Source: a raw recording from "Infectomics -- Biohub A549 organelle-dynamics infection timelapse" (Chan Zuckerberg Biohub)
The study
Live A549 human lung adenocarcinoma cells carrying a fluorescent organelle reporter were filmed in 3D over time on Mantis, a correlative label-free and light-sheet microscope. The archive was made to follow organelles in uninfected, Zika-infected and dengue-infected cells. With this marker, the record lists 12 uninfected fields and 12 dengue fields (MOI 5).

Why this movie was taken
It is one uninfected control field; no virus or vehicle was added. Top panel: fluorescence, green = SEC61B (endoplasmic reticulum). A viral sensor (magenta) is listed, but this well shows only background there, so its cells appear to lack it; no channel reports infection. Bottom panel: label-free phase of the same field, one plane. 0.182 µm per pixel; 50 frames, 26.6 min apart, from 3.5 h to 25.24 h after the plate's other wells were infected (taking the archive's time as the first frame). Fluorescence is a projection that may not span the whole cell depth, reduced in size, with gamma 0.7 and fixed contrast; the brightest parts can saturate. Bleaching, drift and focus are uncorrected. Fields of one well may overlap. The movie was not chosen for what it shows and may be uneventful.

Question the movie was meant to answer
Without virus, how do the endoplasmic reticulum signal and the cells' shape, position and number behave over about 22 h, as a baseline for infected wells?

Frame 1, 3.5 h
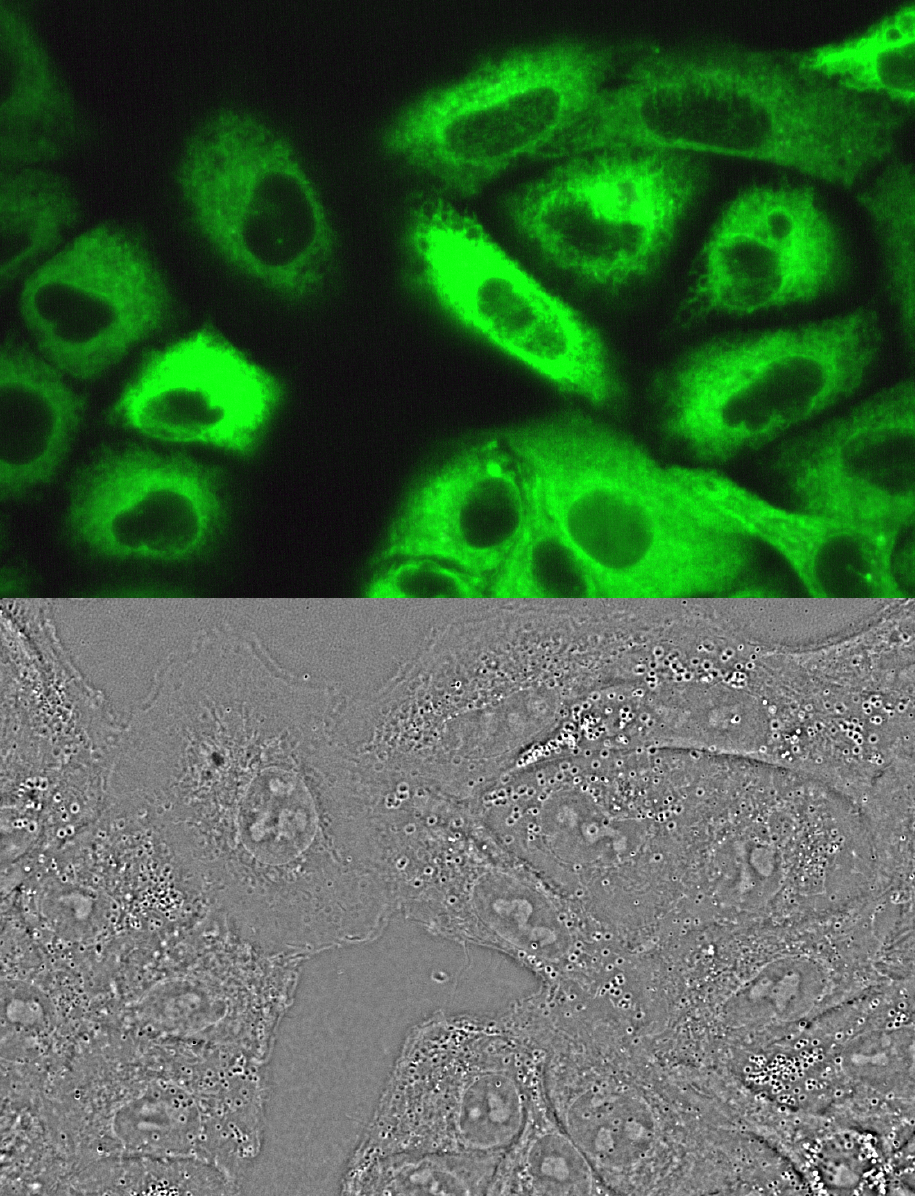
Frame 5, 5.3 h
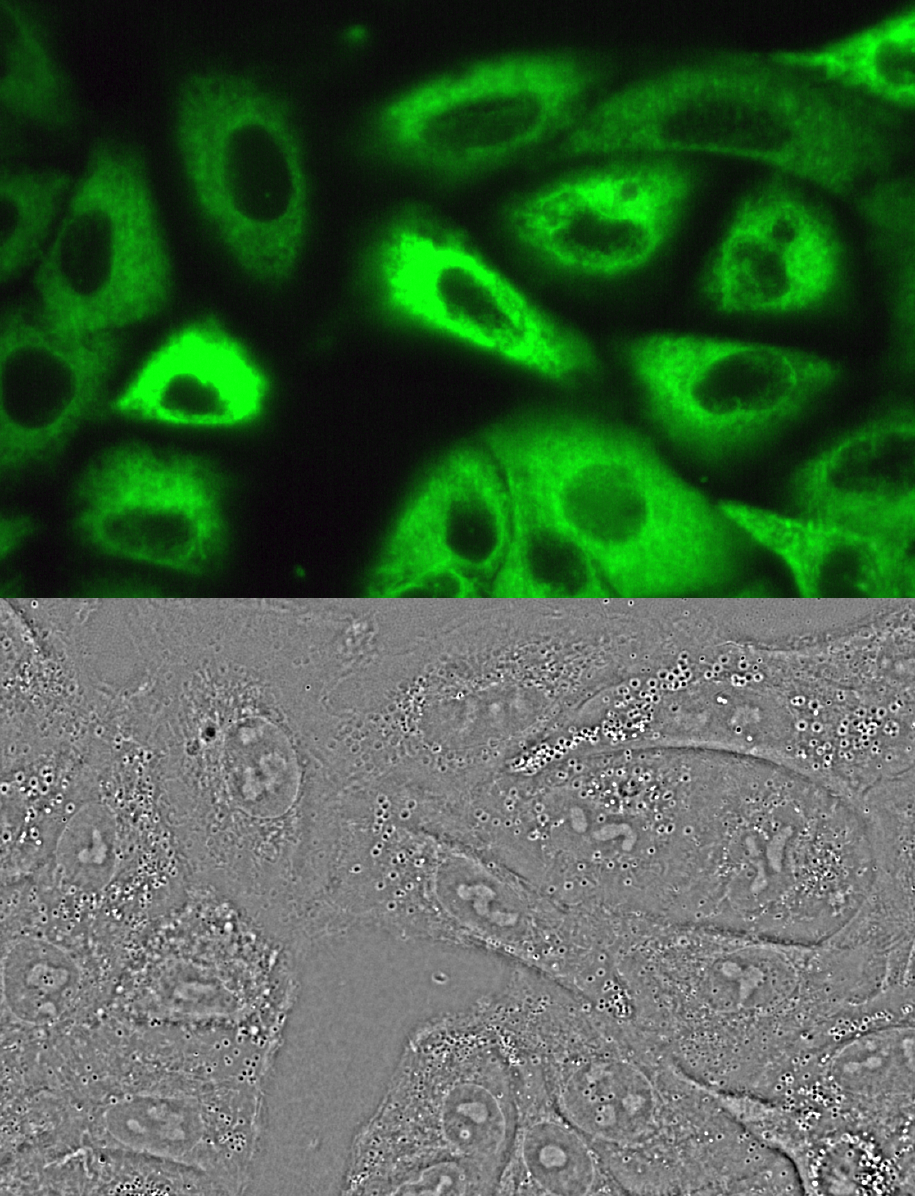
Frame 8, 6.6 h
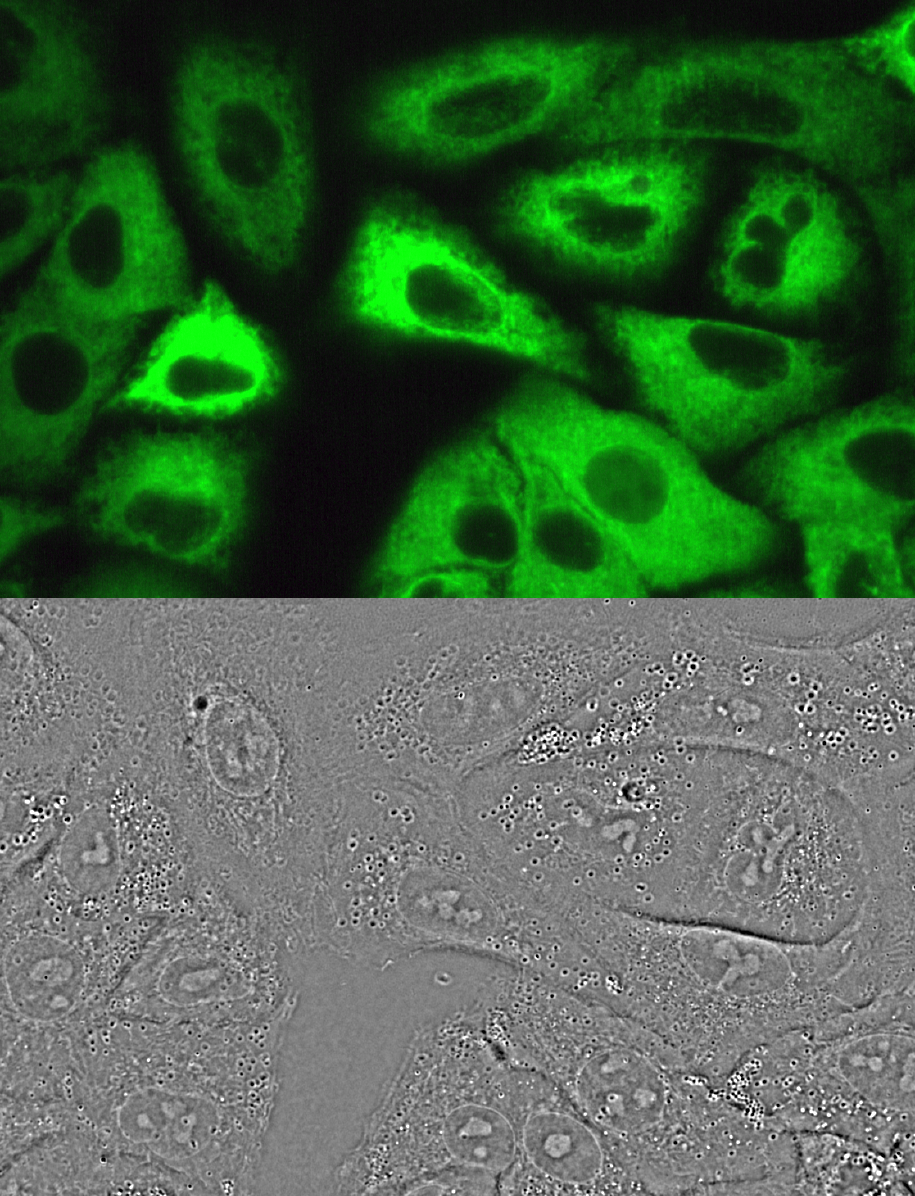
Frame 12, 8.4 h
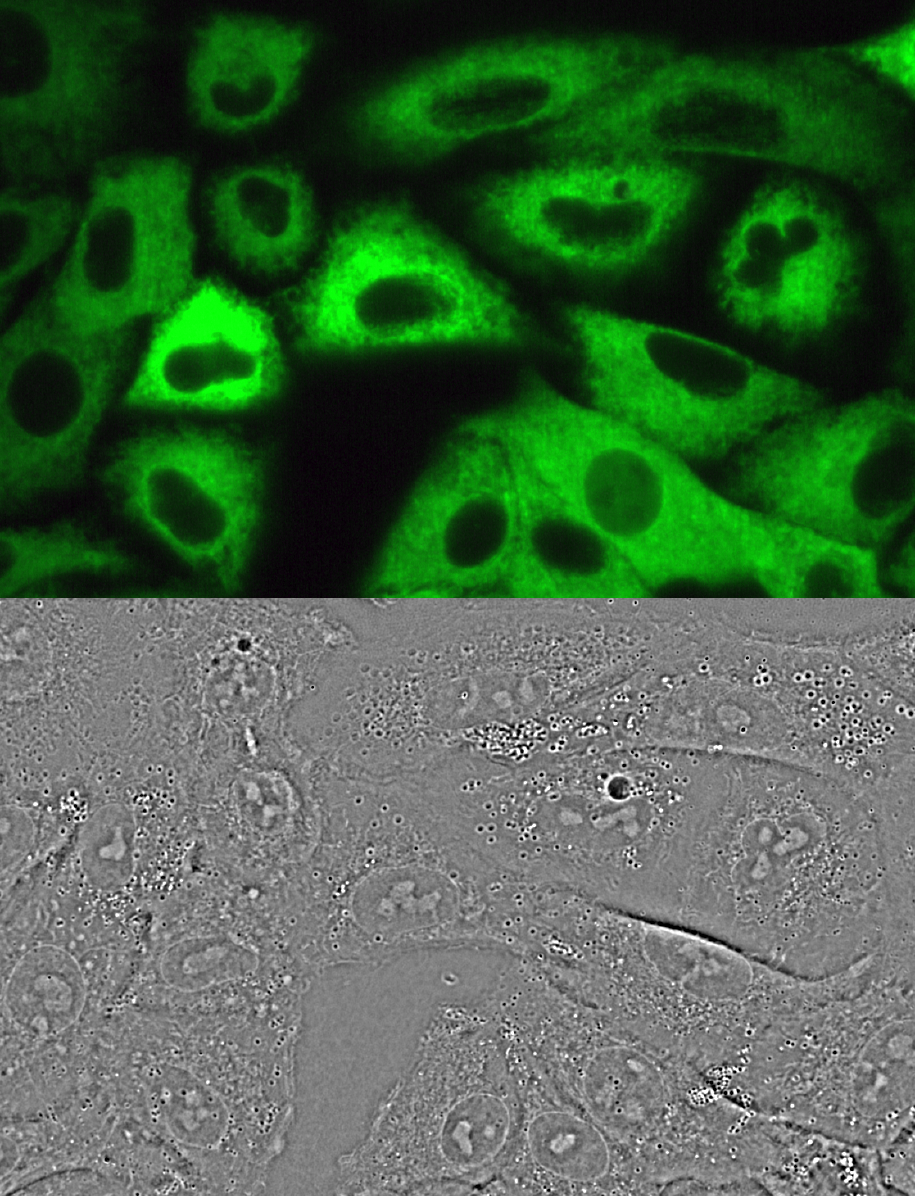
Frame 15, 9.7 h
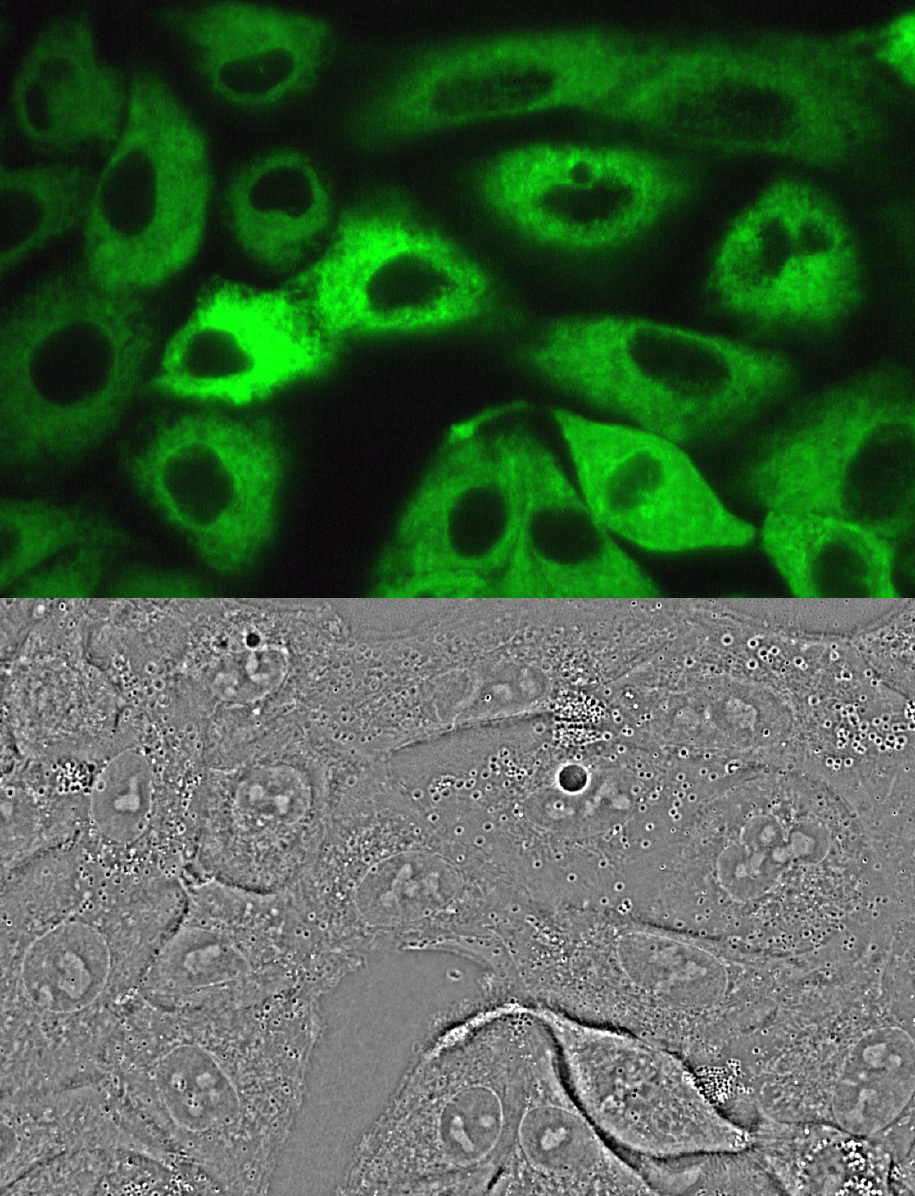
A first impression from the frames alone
Hazy, reporter-positive nucleus that appears to be passed to both daughters. Seen: from 3.5 to 8.8 h this cell's nucleus holds clear diffuse SEC61B signal, while two adjacent nuclei in similarly bright cytoplasm stay dark. After the division, both daughters' nuclei look hazy again and stay so to 25.2 h. The mother's nucleus seems to contain small darker spots, and its cytoplasm looks smooth rather than reticular. Established: SEC61B is a tail-anchored ER membrane protein and should outline the nucleus, not fill it. Inference: this lineage may carry some soluble, cleaved or mistargeted reporter that re-enters the nucleus after mitosis. ER lying above and below the nucleus in thick cells is the main alternative. If the signal is nucleoplasmic, ER measurements from such cells would mislead, infected or not.

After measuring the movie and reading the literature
Some ER-reporter cells have glowing nuclei
In one uninfected cell and both its daughters (one lineage, one division), an ER label also glows smoothly inside the nucleus, probably because some of the label is loose instead of anchored in the ER membrane; similar cells appear in three of five other movies opened, but the cause is untested.

SEC61B is a tail-anchored ER membrane protein, so its reporter should outline the nucleus and leave it dark (established). The direct test of the exception reported here, optical sections through mid-nucleus, could not be run: only a projection is available.

Seen: one uninfected cell has a nucleus at 0.415 of its cytoplasmic signal, and both daughters have about 0.43 and 0.49 to the end (3 of 3 nuclei, one division). Two adjacent nuclei average about 0.14. The first reader's observation is confirmed.

Could projection have produced it? It can: an ordinary daughter cell elsewhere in the field reaches 0.48 as ER comes to lie over its nucleus. That nucleus is net-like and its ratio drifts. The lineage's haze is smooth and stable, is lower where phase shows nucleoli (mean r -0.32 to -0.42; rotated controls and dark neighbours near zero), and is even again within one 26.6-min frame after chromatin appeared as a darker body. Against this, a simpler nucleolar-dip measure did not separate hazy from dark nuclei, and the correlations vary widely by frame. Projection also mixes depths, so 0.4 is not a concentration ratio.

The best independent test comes from other cells. In well B4 a magenta sensor stays mainly outside nuclei. In 5 of 5 measured cells of one dim colony green nuclear ratios are 0.77-0.91 but sensor ratios 0.33-0.48; four neighbours have green 0.15-0.24 and sensor 0.28-0.66. One cell in another B4 movie has green 0.45-0.48 and sensor 0.29-0.35, although its chosen neighbour reached green 0.37, a narrow margin. Overlap should raise both channels. Two of the five colony nuclei had weak nucleolar correlation and poor outlines, and autofluorescence is not excluded for that dim colony. Another B1 movie holds one similar cell. Thus 3 of 5 opened movies have hand-picked examples; two, including the only dengue movie opened, showed none in four viewed frames. Frequency was not measurable.

Inferred: part of the reporter is not membrane-bound (about 85% for this lineage). Untested: why. Truncated transgene, cleavage and failed tail-anchor insertion cannot be told apart, and one division does not show genetic inheritance. A blot, FRAP or insert sequencing would decide.

The record does not mention this, and no paper was found. The nearest paper opened reports partial biosensor expression in A549 after lentiviral recombination (PMC4542544), without an ER protein or nuclear haze. Free fluorescent protein in nuclei is familiar; what is left as new is its presence in some cells of this reporter line. The use is practical: such cells should be flagged before they serve as an ER baseline.

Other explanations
1. ER above/below the nucleus, cell thickness or projection (about 10% for this lineage). A real case is in this movie: 1 ordinary daughter nucleus rises from 0.18 to 0.48 (0.40 at frame 50). It is net-like (texture 0.062-0.074 against 0.026-0.042) and drifts. N/C alone is therefore not diagnostic.
2. Glare or saturation (about 1-2%): the brightest ordinary nuclei have N/C about 0.09, and the B4 colony is dim but hazier.
3. Autofluorescence: very unlikely for the bright lineage; not excluded for the dim B4 colony, where no reporter-free standard was measured. Reporter-poor cells elsewhere look dark in the nucleus (by eye).
4. Inner nuclear membrane or nucleoplasmic reticulum (about 2%): expected as rims, lines or folds; the haze is smooth, but fine folds below resolution are not formally excluded.
5. Viral protease cleavage: not applicable to these uninfected cells. Another cellular protease is part of the best explanation, not excluded.
6. Dying or stressed cell: unlikely; the mother divides and both daughters spread.

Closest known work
Nearest opened: PMC4542544 (passages). Same: A549 cells in which lentiviral delivery gives cells expressing only part of a designed fluorescent construct. Differs: recombination between YFP and CFP genes, no ER protein, no nuclear haze. Whether this SEC61B line was lentiviral is unknown, so it supports possibility only.
PMC9640912 (opened at passages): a designed ER-anchored FP-NLS reporter moves to the nucleus when dengue protease frees it. Same: losing the anchor moves signal to the nucleus. Differs: NLS, infection-dependent.
PMC5584251 (opened at passages): apparent nucleoplasmic Sigma-1 receptor was nucleoplasmic reticulum by EM; a caution for our reading.
PMC4582399, PMC6019657, PMC3884127: not opened, openings only.
Entry of free GFP into nuclei is established knowledge. Left as new: only that some cells of this A549 SEC61B line show it, in one case in a mother and both daughters.

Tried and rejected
Automatic nucleus census: missed the B4 colony, flagged gaps between cells, short tracks; not used for frequency. Nucleolar-dip measure: did not separate hazy from dark nuclei. N/C alone: rejected, ordinary nuclei under ER reach 0.48. Chromatin/cytoplasm comparison: statistics not matched, kept only as weak support. Phase correlation in the B4 neighbours was scattered (-0.12, -0.01, 0.29, 0.56), so one-frame values there are noisy. Outlines failed at frame 22 (right daughter) and frame 49 (neighbour 1).

